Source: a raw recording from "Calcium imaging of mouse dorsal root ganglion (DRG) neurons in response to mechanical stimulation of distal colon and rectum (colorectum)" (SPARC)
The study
The authors image dorsal root ganglia (DRG) still connected to the mouse colorectum ex vivo, to characterise how colorectal sensory neurons respond to mechanical and chemical stimuli of the gut and where these neurons lie in thoracolumbar and lumbosacral ganglia.

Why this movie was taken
It is one of many recordings across ganglia, animals and stimuli, not chosen for what it shows. It films the L6 DRG of a male mouse, 20 weeks, zymosan group. VGLUT2 sensory neurons express GCaMP6f (brighter when calcium rises); only a small share of a ganglion's neurons serve the colon. The stimulus, read from the file name, is probably graded colorectal distension (steps from 15 to 60 mmHg); onset times are not recorded. Widefield, 175 frames over about 35 s (timed from this mouse's other recordings), one kept in 12, so brief events can be missed. Scale unknown. Top: fluorescence as deposited, reduced in size. Bottom: same field, aligned, showing each spot's rise over baseline relative to its surroundings (black none, white 5%), lightly smoothed. It hides field-wide changes; focus shifts, movement or debris can light it up, and rings or crescents appearing when tissue shifts are probably dust on the optics.

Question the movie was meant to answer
Do any neurons in this ganglion change their calcium signal during the recording, and if so which, when and for how long?

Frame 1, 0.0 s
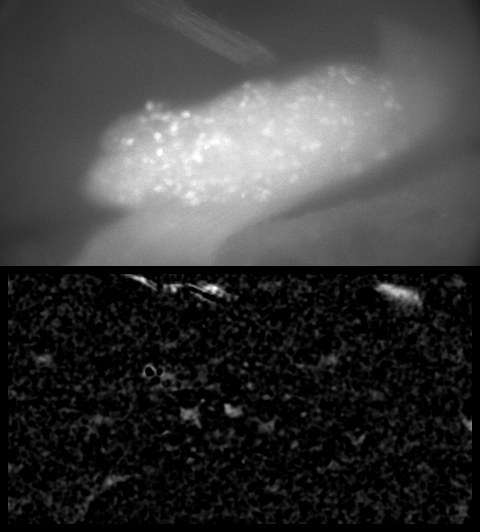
This L6 dorsal root ganglion holds the cell bodies of lumbosacral sensory neurons, each with one axon that splits toward the periphery and the spinal cord. The rounded bright spots are probably somata expressing GCaMP6f, crowded through the ganglion and clearest along its edges; the haze between them is light from deeper cells and axons. Paler, spot-free tissue continues from both ends, probably nerve and root.

When the colorectum is stretched, mechanosensitive endings in its wall depolarise and fire. From other work, spikes that invade the soma open voltage-gated calcium channels, so GCaMP brightens quickly and fades over a second or more as calcium is pumped out or sequestered. Distension, if that is the stimulus, should therefore light up only the few colonic afferents; zymosan, an inflammatory agent, is used to sensitise them.

At the start the ganglion looks mostly quiet. Resting brightness differs between somata, which may reflect indicator amount or depth as much as calcium. Two small patches in mid-ganglion sit modestly above baseline, but they are probably dust shadows rather than active neurons, because the same marks stay fixed in the camera's view in another recording where the ganglion lies elsewhere. The stronger streaks lie on the loose fibre and tissue edge outside the soma field, so they probably report movement.

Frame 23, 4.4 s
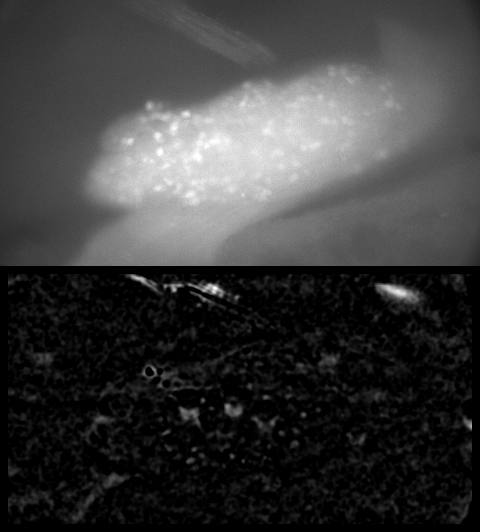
No neuron in the ganglion shows a convincing calcium response over these four seconds, so colonic afferents are either not being driven yet or are firing too weakly to load their somata with visible calcium. The ganglion hardly moves, so nothing yet suggests a pull from a distending gut. The two mid-ganglion patches keep the same shape and strength throughout, as dust shadows on a still ganglion would; a brief burst should rise and then fade.

By 0.8 s a scatter of small, faint spots is discernible through the middle and lower ganglion, and it then barely changes. Some may be somata, but so many weak, steady rises together suggest that the tissue sits slightly away from its average position or focus, rather than selective input from the gut. Bright somata on the ganglion's edge have dark centres with thin rims, again pointing to such an offset rather than calcium entry.

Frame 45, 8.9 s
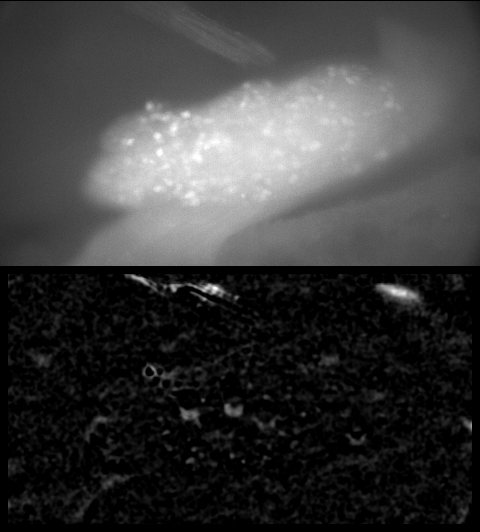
Nearly all of the ganglion's neurons stay quiet to 8.9 s, with one weak exception. Near the end of the ganglion away from the bright edge somata, a small filled spot rises by about 1.5% around 5.6-6.2 s and is gone by 6.6 s. A few spikes in a dim, deep neuron could do this, but no distinct soma shows there and the image jitters slightly at the same time, so it is only a tentative candidate. From other work, sustained firing would hold somatic calcium up for longer, so it should have shown in well-focused cells.

The faint spots in the middle and lower ganglion weaken slightly together by the end, with no cell following its own time course. The ganglion also makes its first small movement at about 8.4 s, a fraction of a soma's width, which explains this better than many neurons clearing calcium in step. The mid-ganglion dust shadows and the dark-centred edge somata change little. This movement could be the first gentle pull of a low-pressure distension, but it is too small to show that; no clear colonic afferent is recruited here.

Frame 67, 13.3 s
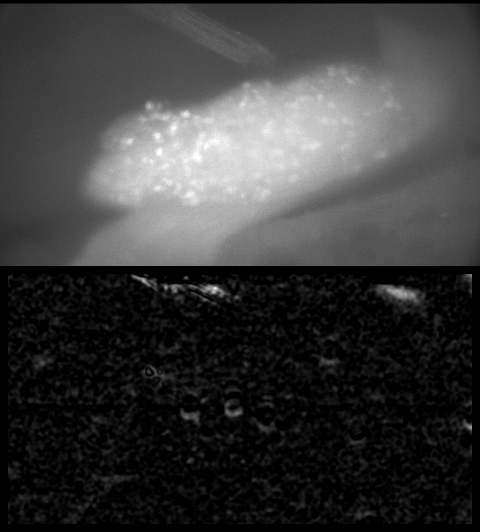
One neuron in the lower part of the ganglion, near its margin, gives the first likely calcium response. Its small, filled spot appears at about 10.7 s, reaches roughly 1.5% by 11.3-12.1 s and is already declining by 13.3 s. No other soma measured rises by even a third as much. The ganglion is nearly still when the rise starts, so displacement explains it poorly. A short burst of spikes would load the soma like this, and calcium clearance would give the slower fall.

The tissue then starts to move. From about 12.1 s the ganglion creeps by roughly half a soma's width, the faint spots in the middle and lower ganglion fade together, and the dark centres and rims of the edge somata shrink. Many neurons are unlikely to change calcium in step like this; the somata are probably moving away from where they began and through their average position. At 13.3 s the mid-ganglion patches become crescents with stacked arcs, as dust shadows do when tissue slides beneath them.

The creep probably reports a distending colorectum pulling on its nerves: this ganglion moves at a similar time in a second distension recording, and stays still in recordings with luminal flow. The neuron fired before this larger pull, so its burst is not a simple response to it.

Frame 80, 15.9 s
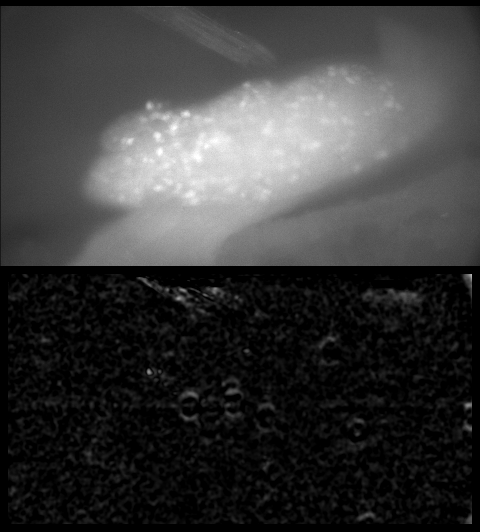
The lower-margin neuron clears its calcium while the ganglion is still being carried slowly through the field. Its spot fades from 13.3 s and is lost by about 14.5 s, so calcium stayed raised for between three and four seconds in all. It fades alone and gradually, as extrusion and sequestration after a short burst would produce.

The other changes follow the movement. The crescents in mid-ganglion become paired arcs and rings, and similar rings form farther along the ganglion; they change together without filling in, which supports dust on the optics. Two adjacent somata on the ganglion's edge lose their dark centres and thin rims and turn into small bright spots, clearest by 15.9 s, and a fainter spot appears on another edge soma from about 13.5 s. Calcium entry could do this, but their brightening keeps pace with the displacement, which levels off near 15.3 s at about one soma's width. These are among the sharpest cells, so position and focus are the likelier cause.

Slow motion that then flattens fits a distension step stretching the gut and pulling on its nerves better than aimless drift, although no stimulus time confirms it.

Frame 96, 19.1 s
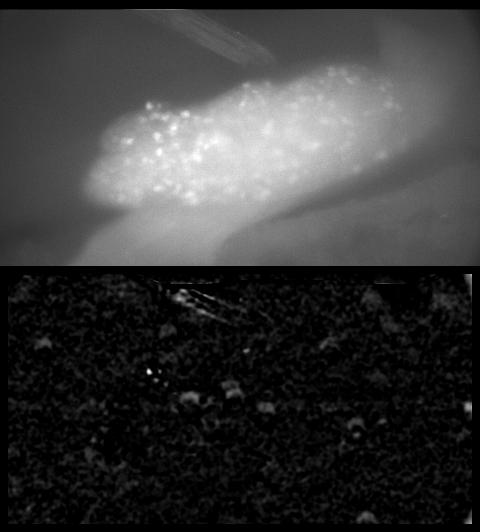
The ganglion creeps on to about 16.9 s, slips partly back by 18.1-18.5 s, then jumps farther than before by 19.1 s. No neuron shows a response that can be separated from these movements, and the lower-margin neuron stays at baseline. The mid-ganglion arcs and rings turn into short filled patches together, as dust shadows would when tissue moves beneath them, and the loose fibre's streaks rearrange at the same moment.

The sharp edge soma follows the tissue. It brightens to about 16.5 s, weakens during the slip back, then brightens strongly with the jump, when two or three smaller spots appear beside it. The other edge soma, faintly raised since about 13.5 s, strengthens slightly too. Distension recruiting a few colonic afferents could coincide with a pull on the nerve, but cells that dim and brighten with every change of position are more simply explained by displacement.

Release followed by a larger pull is what successive pressure steps should do to a tethered ganglion. In this preparation distension has been given as 15, 30, 45 and 60 mmHg steps of 5 s (PMC6513768), and the same slip and jump occur at nearly the same time in this ganglion's other distension recording. A pressure step is therefore a probable cause.

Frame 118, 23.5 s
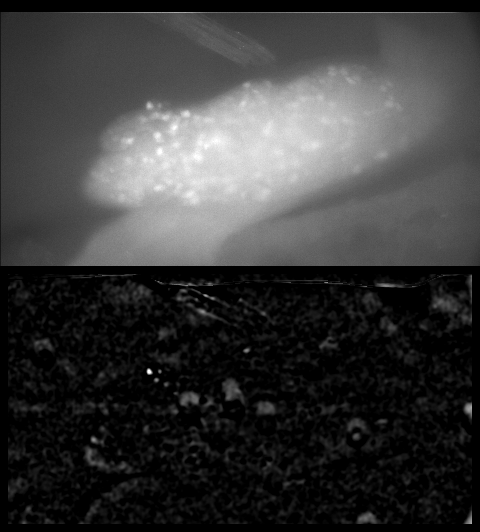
The ganglion stays in its displaced position, creeping slightly farther until about 22.1 s, and the edge soma that brightened with the step stays bright for more than four seconds. It does not fade as a calcium burst would, and it even rises a little as the creep continues. Its smaller neighbours hold too, and the other edge soma remains raised. A slowly adapting colonic afferent firing through a held distension could keep calcium up like this. But several adjacent cells stepping together and then following the tissue fit a lasting change in position or focus better.

Movement also shows at the tissue borders: by 19.9 s a crescent with a small spot strengthens along the ganglion's blunt end, and a fainter arc follows the margin of the adjoining nerve or root. Both persist, as an outline displaced against darker surroundings would. Faint rims around darker centres in the lower ganglion also suggest displaced somata. The lower-margin neuron stays at baseline throughout this plateau, so if the gut is being held distended, that stretch does not drive it, and no other neuron shows a rise separable from the shift.

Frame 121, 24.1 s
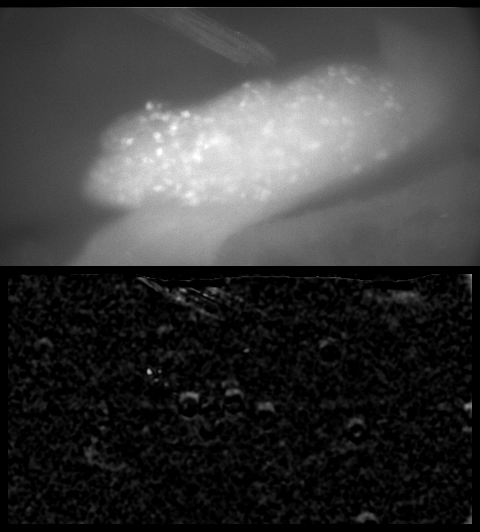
The ganglion is moving again, and the edge soma that had stayed bright since 19.1 s now dims as it does. The change starts weakly at 23.7 s and is clear by 24.1 s: this soma becomes smaller and fainter, its neighbours almost disappear, and the other edge soma weakens. Over the same half second the crescent on the blunt end weakens, the arc along the adjoining nerve or root is lost, and the mid-ganglion dust shadows turn back into arcs over dark centres.

This is not the fade in a still ganglion that would have favoured calcium clearance. Cells, tissue margins and dust shadows change together as the ganglion returns by roughly one soma's width, so the plateau was probably displacement too. A pressure step ending in the colorectum would release the nerves like this, and this ganglion makes the same return at the same time in its other distension recording, which makes drift unlikely.

The lower-margin neuron behaves differently. From about 23.9 s it begins to brighten, faintly but in the same place as its burst near 11.5 s, while the displaced cells are dimming. That opposite course points to calcium entry.

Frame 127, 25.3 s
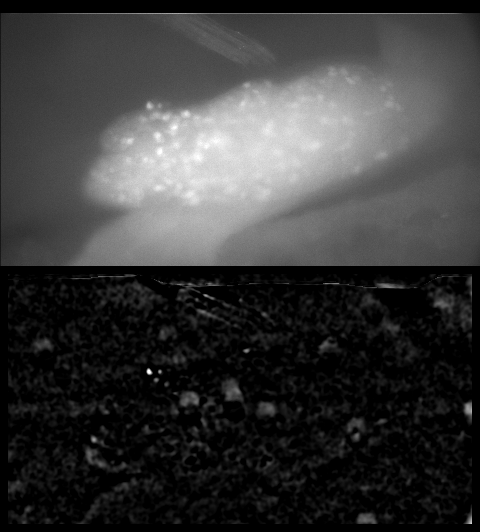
The lower-margin neuron fires again. Its small, filled spot, faint at 24.1 s, climbs to almost 2% at 24.7 s, then falls by about half by 25.1 s. It lies on the same soma that rose near 11.5 s, to within a small fraction of its width, so one neuron has now responded twice. It rises alone while the sharp edge soma stays dim and the dust arcs weaken, so displacement should be adding little. A brief burst in one afferent would do this. It comes as the tissue relaxes, which may mean that release of the stretch excites the cell, but two events cannot separate that from spontaneous firing.

From 25.1 s the ganglion jumps again, farther than before. The edge soma and its neighbours brighten just as the blunt-end crescent and nerve-margin arc return and the dust shadows fill in. This repeat of the 19.1 s pattern strengthens the case that position, rather than calcium, drives those cells. The lower-margin neuron instead keeps fading through the jump, leaving only a weak residue by 25.3 s, so the renewed pull does not excite it.

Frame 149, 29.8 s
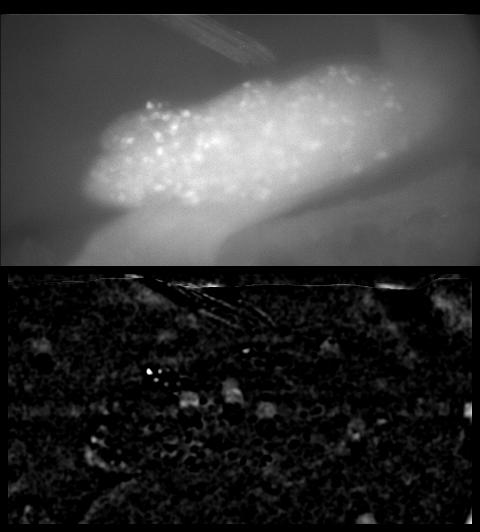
The ganglion is held in its most displaced position, about two soma widths from where it began, and no neuron shows a new calcium response. The edge soma and its small neighbours stay bright for over four seconds with almost constant relative strengths, much as they did after 19.1 s. An afferent firing through a held distension could sustain calcium, but some adaptation or fluctuation would be likely. A second flat plateau, again accompanied by the blunt-end crescent and nerve-margin arc, fits a repeated change in position better. Plateaus of about five seconds, each larger than the last, are what rising pressure steps in the colorectum would probably impose.

From 26.1 s, many somata in the middle and lower ganglion show dark centres with brighter rims more clearly, and the dust patches change slightly. Calcium falling in so many neurons at once is improbable, so these cells have probably just shifted or defocused a little further.

The lower-margin neuron finishes clearing its calcium: the residue of its burst at 24.7 s fades to baseline by about 27.6 s. It then stays quiet although the pull is at its strongest, so sustained distension does not appear to drive it.

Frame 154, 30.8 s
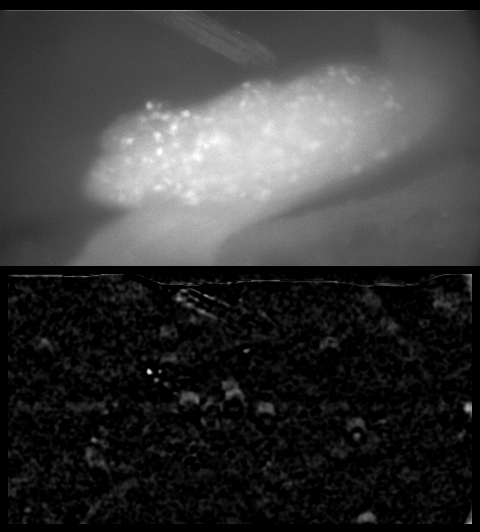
The ganglion is easing back toward its average position, and the lower-margin neuron is just beginning to brighten again. Its spot is still indistinct but has risen above baseline since about 30.6 s, to roughly half a percent at 30.8 s, on the same soma as the earlier bursts. As near 24 s, this starts while the pull is being released.

From about 30.0 s the blunt-end crescent and the arc along the adjoining nerve or root fade, and the rims around somata in the middle and lower ganglion largely disappear. The dust patches thin into arcs over the same period. So many neurons clearing calcium together is unlikely, so this is probably a return movement, slower than the jumps near 18.7 and 25.1 s. It ends a plateau of about five seconds, as the end of the last pressure step would.

The bright edge soma weakens as the tissue returns and its small neighbours fade. Its brightness at each position is close to what it was when the ganglion passed through that position before, so there is no lag that needs residual calcium to explain it.

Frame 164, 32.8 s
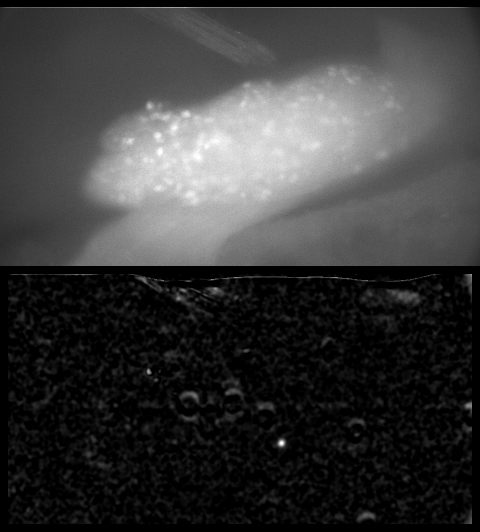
The lower-margin neuron now gives its strongest calcium response. Its compact, filled spot climbs from baseline near 30.6 s to about 4% by 32.0 s, pauses briefly, then climbs on to about 5% at 32.8 s. It is the soma that rose near 11.5 and 24.7 s, now more than twice as bright as in those bursts. It brightens alone while the dust shadows thin into arcs and rings, so displacement explains it poorly. GCaMP6f can respond to a brief burst within a fraction of a second, so a climb over two seconds in two stages suggests repeated firing that loads the soma with calcium. The raw soma barely stands out, perhaps because haze dilutes its signal.

The rise comes as the ganglion returns from its largest displacement, not while it is held there. A stretch-activated afferent should instead have fired during the pull. Possible causes are an off-response to release, fluid flow over the mucosa as the gut empties, nerve traction, or spontaneous firing; the movie does not separate them.

The bright edge soma dims and its neighbours nearly vanish as the ganglion keeps easing back, in step with its position.

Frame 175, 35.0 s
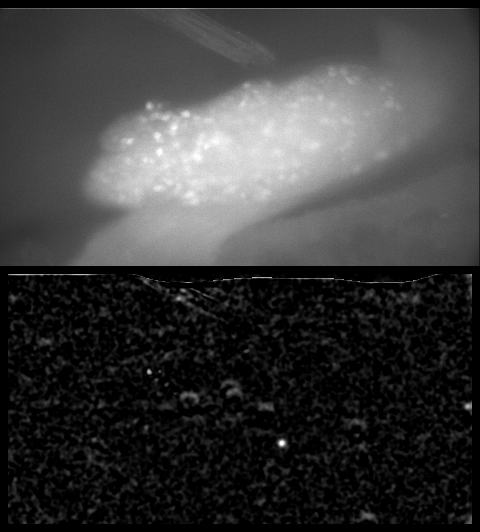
The lower-margin neuron keeps its calcium raised to the end of the recording, but the level is not flat. Its compact spot peaks at about 5.5% near 33.0 s, sags to about 4% at 34.0 s, then climbs to almost 6% by 34.8-35.0 s. The rise that began near 30.6 s therefore lasts at least 4.4 s. Partial clearance followed by a new climb suggests that firing slackened and resumed, rather than one burst fading or perfectly steady discharge.

The ganglion hardly moves during the sag, and the edge somata do not share it, so displacement is unlikely. A settled particle is also unlikely: the same soma brightens and fades in other recordings of this ganglion in which luminal flow was the stimulus and the tissue stayed still. Those recordings also show that this neuron needs no pull on the ganglion to become active.

The edge soma and its faint neighbours hardly change, probably a residual offset. This recording therefore offers one clear responder, its final recovery unrecorded. It was quiet while the ganglion was most displaced, so activation by held colorectal distension is not supported, and its target organ remains unproven.

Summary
This L6 ganglion holds sensory neuron somata whose peripheral axons reach the gut and other targets. Stretching the colorectum should make colonic afferents fire, and spikes invading their somata should admit calcium and brighten GCaMP6f.

One neuron near the lower margin was active three times. It rose by about 1.5% from 10.7 s and recovered by 14.5 s, rose by almost 2% from 23.9 s, peaked at 24.7 s and recovered by about 27.6 s, then climbed from 30.6 s to about 5.5% at 33.0 s, sagged at 34.0 s and was near 6% at 35.0 s. It was quiet while the ganglion was most displaced.

The ganglion moved first at 8.4 s, crept from 12.1 s, jumped at about 18.7 and 25.1 s with partial returns before each jump, and eased back from 30.0 s. A sharp edge soma and its small neighbours brightened and dimmed with its position, as tissue margins and dust shadows changed too, so they report displacement.

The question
Answered for one neuron. The lower-margin neuron raised its calcium at about 10.7-14.5 s, 23.9-27.6 s and from 30.6 s to the end, the last for at least 4.4 s with recovery unseen. The 35.0 s frame shows it as a filled, isolated spot that is absent at 29.8 s. The same soma is active in two recordings of this ganglion with luminal flow, in which the tissue stays still, so it is a neuron and not a motion artefact.

The edge somata, bright at 23.5 and 29.8 s, are probably not responders. A spot near the far end that rose by about 1.5% near 5.9 s is only tentative. Weak, brief or deep activity could have been missed, and small calcium changes in the moving cells cannot be excluded. Without a stimulus time, the movie cannot show that the responder serves the colon.

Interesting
1. The movement probably reports the stimulus. This ganglion makes almost the same staircase, with jumps near 12, 18.5 and 25 s and release near 30 s, in a second distension recording and none with luminal flow. Plateaus of about five seconds fit published steps of 15, 30, 45 and 60 mmHg for 5 s (PMC6513768). Confidence is fairly high for a distension origin, low for the exact pressures. Logged pressure would settle it. Colonic contraction is less likely if the bath held nifedipine, as in that published protocol.

2. The neuron fired as the pull was released near 24 and 30.5 s, but its first burst began on a nearly still ganglion, the return near 17.5 s gave no clear response, and it stayed silent in the second distension recording despite a matching staircase. An off-response is therefore possible but not consistent. Repeated single steps with logged release times would test it.

3. Activity in both luminal-flow recordings and silence at peak displacement would suit a mucosal afferent, a class that responds to shear but not distension (PMC6513768); fluid leaving the gut at release could then excite it. Ongoing firing, perhaps sensitised by zymosan, fits as well. Confidence is low. Long baseline recordings, then flow and distension given separately, would distinguish these.

